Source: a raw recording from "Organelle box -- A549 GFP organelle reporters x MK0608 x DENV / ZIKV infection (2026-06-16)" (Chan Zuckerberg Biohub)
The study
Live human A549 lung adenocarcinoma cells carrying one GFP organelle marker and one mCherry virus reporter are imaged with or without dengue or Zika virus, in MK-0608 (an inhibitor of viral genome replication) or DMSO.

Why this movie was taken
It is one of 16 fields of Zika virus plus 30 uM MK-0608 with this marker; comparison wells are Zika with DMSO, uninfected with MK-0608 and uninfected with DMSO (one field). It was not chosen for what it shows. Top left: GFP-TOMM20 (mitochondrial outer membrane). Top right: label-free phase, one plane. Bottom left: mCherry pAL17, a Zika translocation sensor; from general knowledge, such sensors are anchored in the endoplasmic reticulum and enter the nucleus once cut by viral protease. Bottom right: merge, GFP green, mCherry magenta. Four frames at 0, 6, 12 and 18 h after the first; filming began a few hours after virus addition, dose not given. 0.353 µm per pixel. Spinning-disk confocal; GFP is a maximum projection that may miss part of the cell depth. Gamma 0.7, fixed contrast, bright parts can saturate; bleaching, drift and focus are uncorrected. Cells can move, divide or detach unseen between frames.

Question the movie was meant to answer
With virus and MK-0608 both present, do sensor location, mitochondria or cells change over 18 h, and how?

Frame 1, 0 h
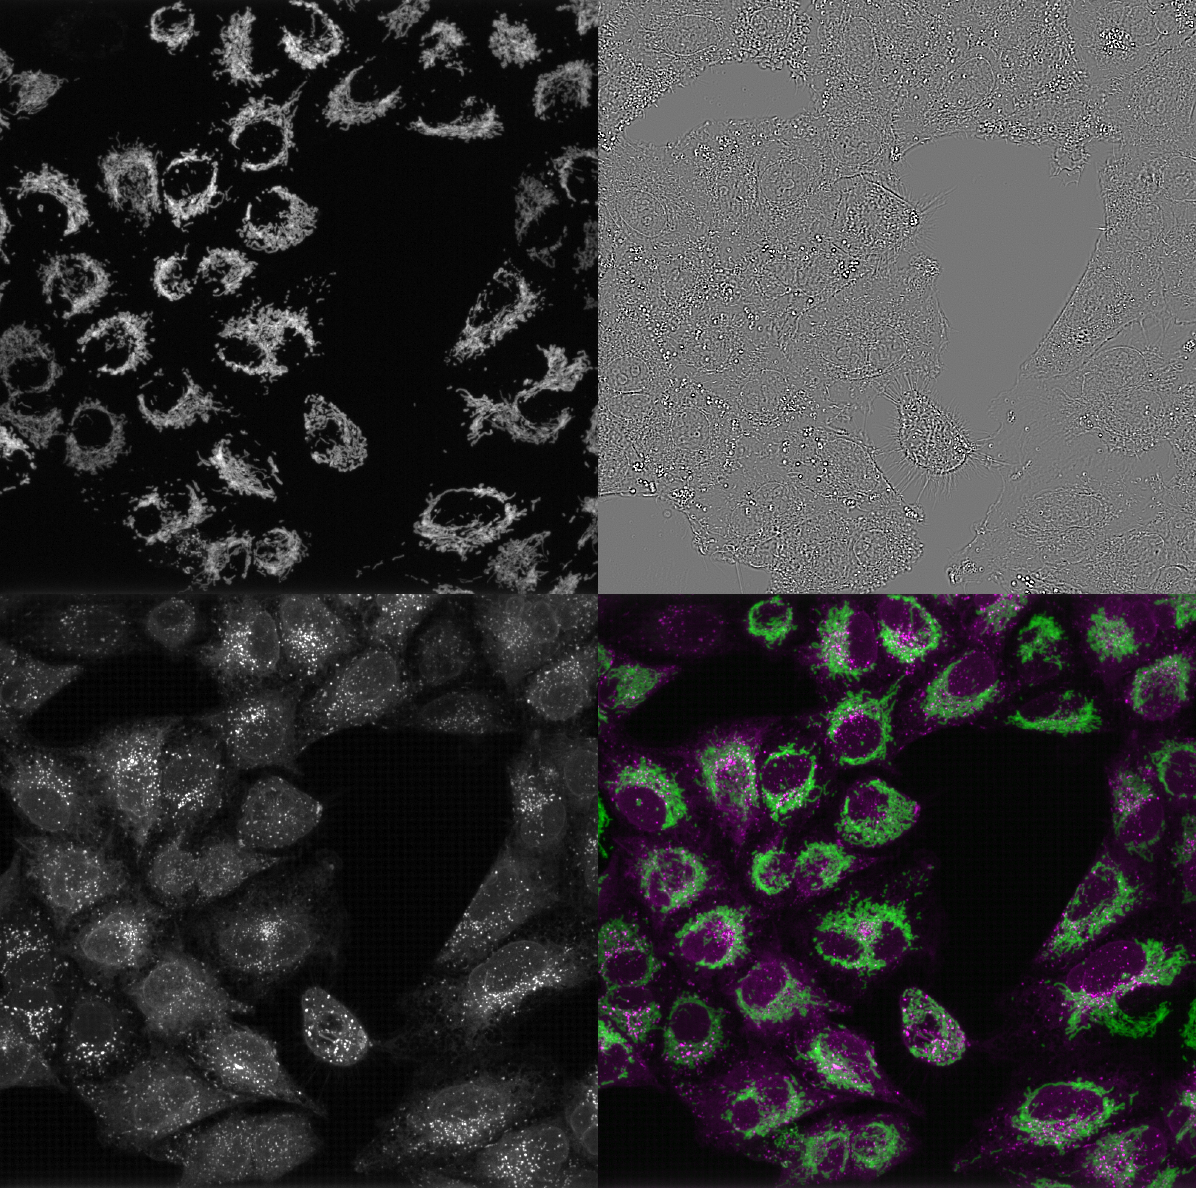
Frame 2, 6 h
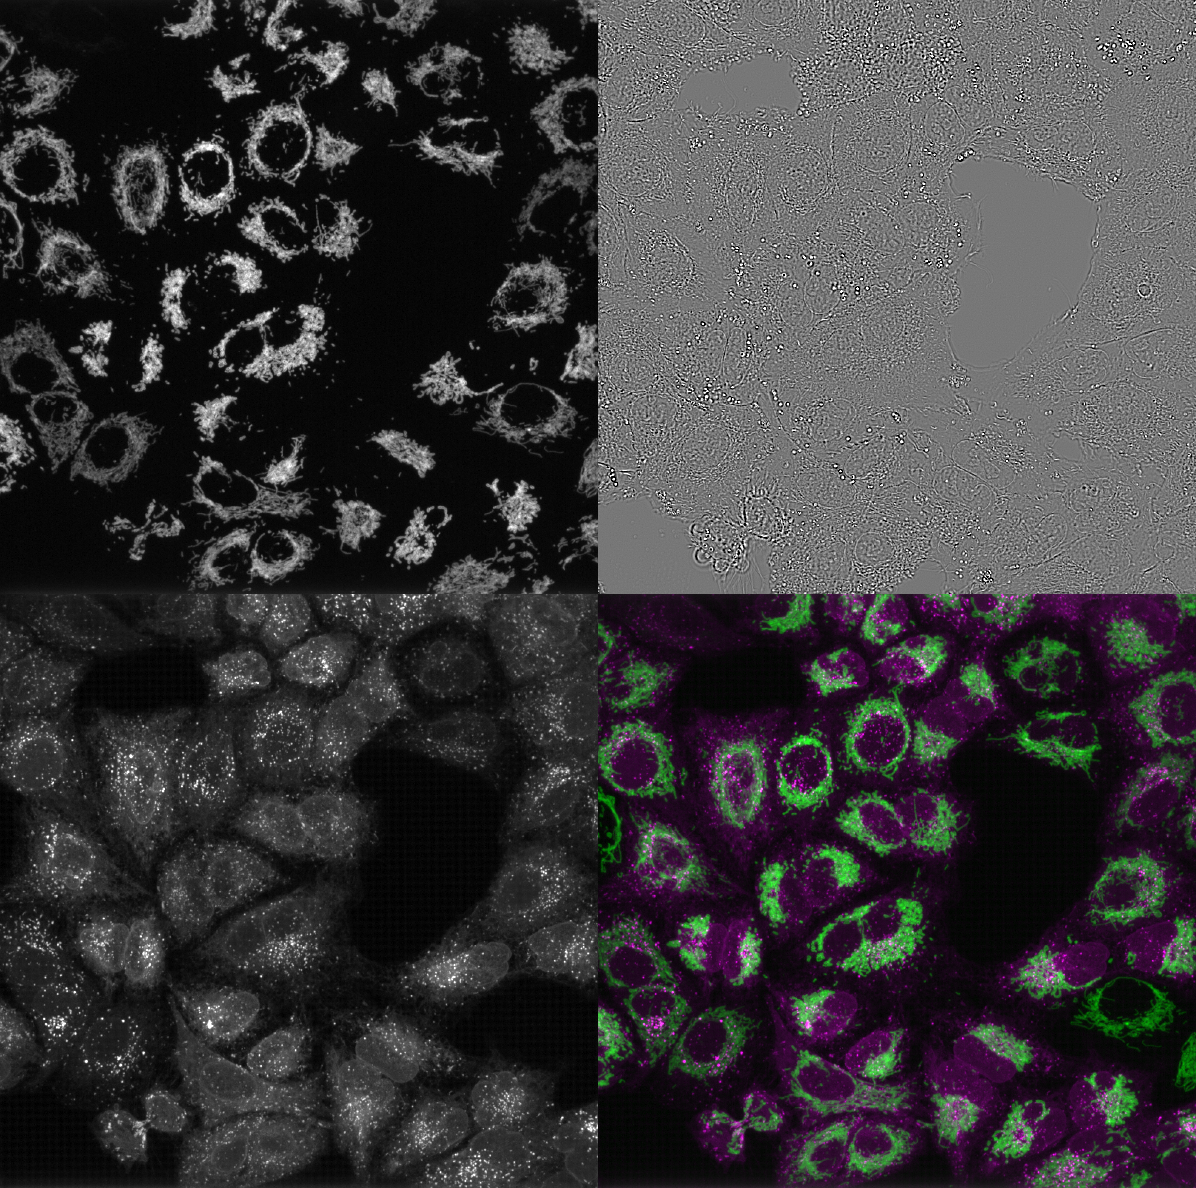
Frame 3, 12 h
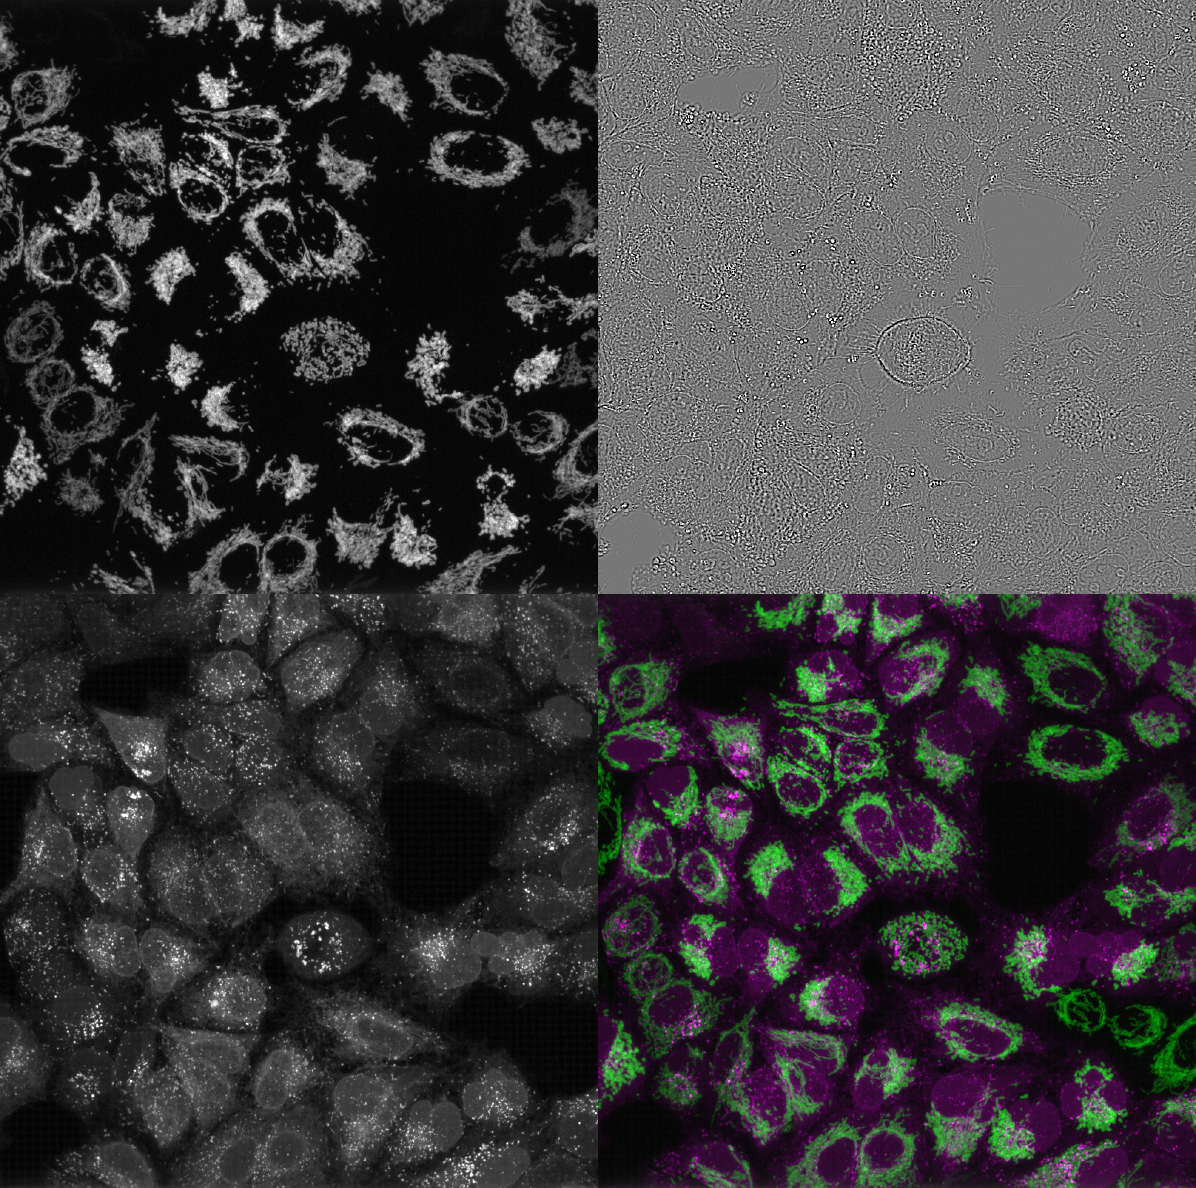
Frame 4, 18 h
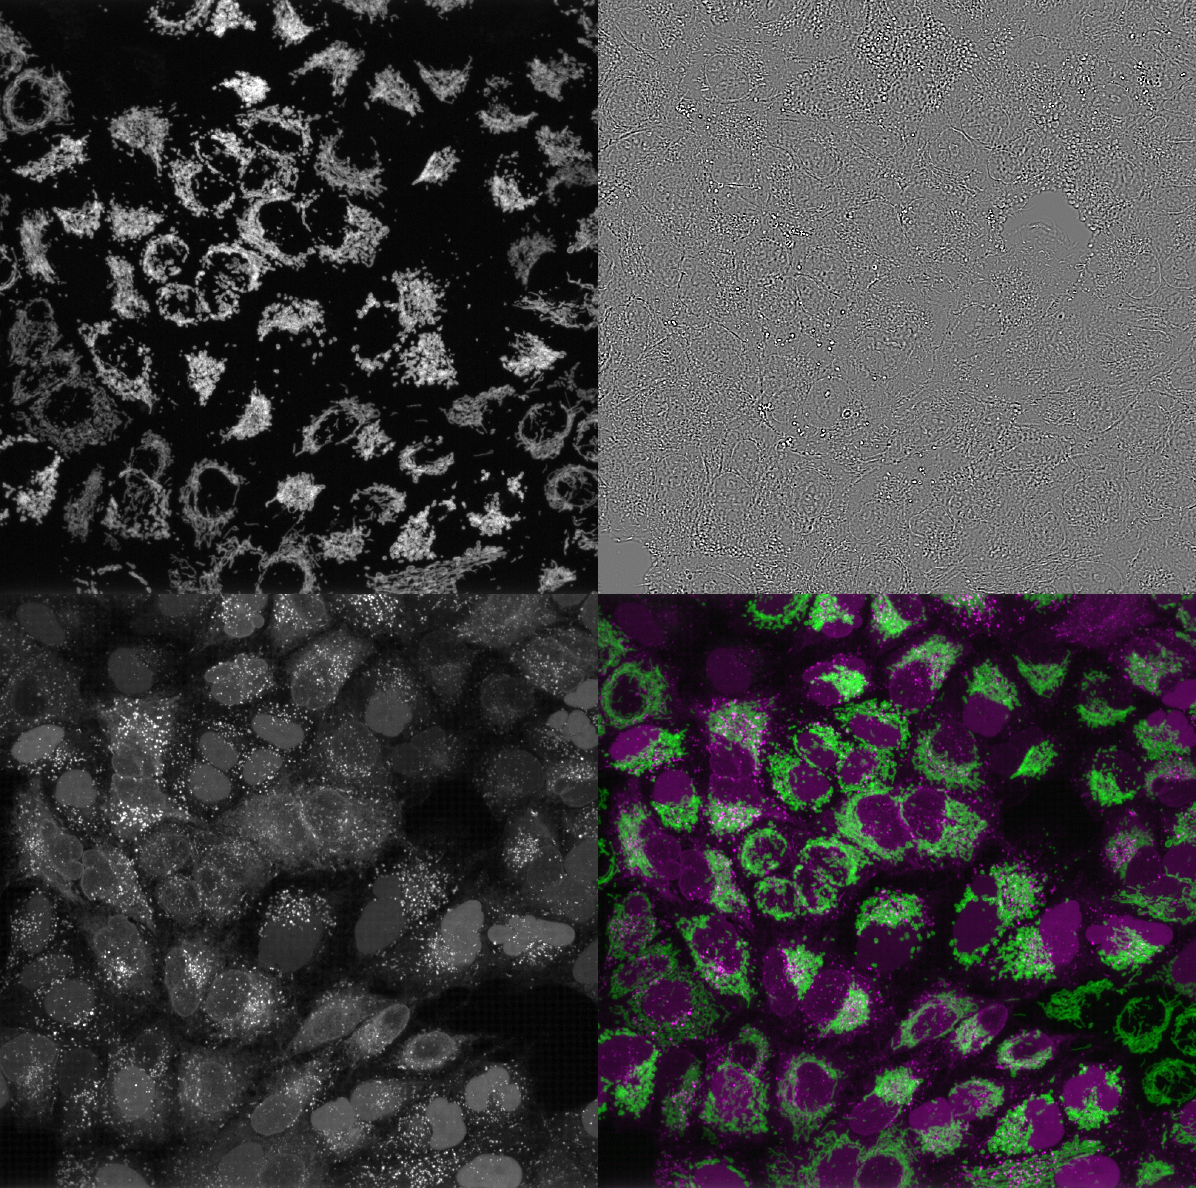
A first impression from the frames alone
Sensor release is late and patchy under MK-0608: delayed, not prevented. Strongly sensor-filled nuclei stay near the uninfected background until 12 h (about 6, 14, 13), then reach about 33 at 18 h, while neighbouring cells keep sensor in the cytoplasm. The notes put an untreated Zika field at 39 by 12 h and 57 by 18 h, uninfected fields at 5 to 13 by 18 h, and a second field of this well at 34. A flat stretch followed by a rise fits protease crossing a threshold after a slowed build-up. The cause is inferred: leaky genome copying, slow protease build-up from incoming genomes, uneven conversion of the nucleoside to its active triphosphate, uneven virus dose, or late-entering virus would all give mixed cells. If incoming-genome translation alone is enough, the sensor reports translation and a positive nucleus does not prove replication.

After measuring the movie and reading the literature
Antiviral-treated Zika cells still switch on, later
In Zika-infected cells given a drug meant to stop the virus copying its genome, the infection sensor still entered the nucleus in 73 of 120 hand-marked cells by 18 h, about the level untreated infected cells reached six hours earlier (82 of 113), but with only one well per condition the drug is not proven to be the cause of the lag.

What could not be tested comes first. These data hold one well per condition and no dose series, viral RNA, protease inhibitor, polymerase-dead genome or time after 18 h. So the drug as cause, the mechanism and the final fraction of positive cells are untested.

What is seen is clear. The Zika sensor sits in the cytoplasm until, by general knowledge and by a published reporter of the same design, viral protease frees it to enter the nucleus. In treated infected cells few nuclei are filled early and many are at 18 h, beside cells that keep cytoplasmic sensor. By hand, 73 of 120 nuclei in two treated fields are positive at 18 h, against 82 of 113 in two untreated infected fields at 12 h and 2 of 64 in an uninfected drug field at 18 h. Automatic counts rise late in 4 of 4 treated fields, earlier in 2 of 2 untreated infected fields, and in 0 of 3 uninfected fields. Filled nuclei in treated cells are also dimmer relative to their surroundings.

Some results trim the claim. The course is not flat until 12 h: 12 of 55 main-field nuclei are already positive then, and two sister fields have 7 and 9 filled nuclei. One treated field at 18 h (67%) matches an untreated one at 12 h (63%), so the lag is about one frame interval and no finer. Whether nuclei slightly raised at 12 h are those that fill later was not significant (p=0.08). Clustering was weak in one field and not significant in the other tested. Marking was not blind.

Projection, gamma and contrast are shared by all arms, and the uninfected wells do not show the effect, so they could shift ratios but not create the difference. Six-hour sampling does limit the timing. Large field overlap is excluded, a thin strip is not.

The best explanation is partial inhibition, about 60%. The nearest paper I opened, PMC4862633, used this compound on Zika in Vero cells: 1.7 log less viral RNA at 22 uM, 3.9 log at 45 uM or more, RNA synthesis from 10 to 12 h. Slowed copying with late protease build-up fits 30 uM. Against it, antigen there was nearly lost at 11 uM. A lower virus dose in this well, or protease from incoming genomes alone, remain at about 15% each.

Incomplete inhibition by this compound, live protease-released reporters and a related nucleoside lowering a dengue protease biosensor are in print. What is left as new is the live per-cell timing under this drug in A549, useful mainly as a caution against treating this well as free of replication.

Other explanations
(1) Incoming-genome translation alone, no copying: about 15%. For: late and dimmer filling. Against: steep 12-18 h rise and 61% positive. Needs viral RNA or a polymerase-dead genome; not available.
(2) Well difference in virus dose, timing or cell state, not drug: about 15%. A lower dose alone could give this 6 h lag. Needs replicate wells; not available. The fields of one well cannot exclude it.
(3) Drug added late, lost, or unevenly activated between cells: about 7% as main cause; may add to the mixture. Addition time is not stated.
(4) Second-round virus: about 2%. Untreated cells are mostly positive by 12 h, early for a second round.
(5) Imaging artefact: about 1%. Dense uninfected drug wells show 2/64 under the same projection and contrast.

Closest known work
Nearest, PMC4862633 (opened, passages): same compound (7DMA) on Zika in Vero; dose-dependent, incomplete RNA reduction at 22 uM, RNA onset 10-12 h, disease delayed in mice. Differs: bulk or fixed endpoints, no sensor, no single-cell timing, no A549.
PMC9640912 (opened, passages): same design of ER-anchored, protease-released nuclear reporter filmed in dengue-infected U2OS; translocation from ~8 h, half-maximum ~14 h, none in mock; cleaved by Zika protease, not by dead dengue protease. Differs: no polymerase inhibitor in the passages read.
PMC5697845 (opened, passages): dengue protease biosensor with 2'-C-methyladenosine (2.5-20 uM), result agrees with virus yield. Differs: 24 h well-level endpoint, dengue.
PMC9587232 (abstract only): modelled lag from Zika infection to replication; no drug.
Left as new: only the live timing of sensor release per cell under MK-0608 in A549.

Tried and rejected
First detector lost bright nuclei to merged objects; replaced. Field overlap: D5 pairs peak at 0.08-0.17, one unrelated pair 0.115; a positive control gives 0.17 for a 60 px shared strip and 0.40 for 150 px, so large overlap is excluded but a thin strip is not. Bleaching and saturation rejected as causes. Strict flat-then-jump rejected. Prediction of later filling from the 12 h ratio was not significant (1.67 vs 1.31, p=0.08, 43 rough links). My first statement that treated cells at 18 h fall short of untreated cells at 12 h was dropped: it held for D5_12 against C5_9 but not for D5_9 against C5_3. Lobed nuclei in treated cells were seen, not quantified.

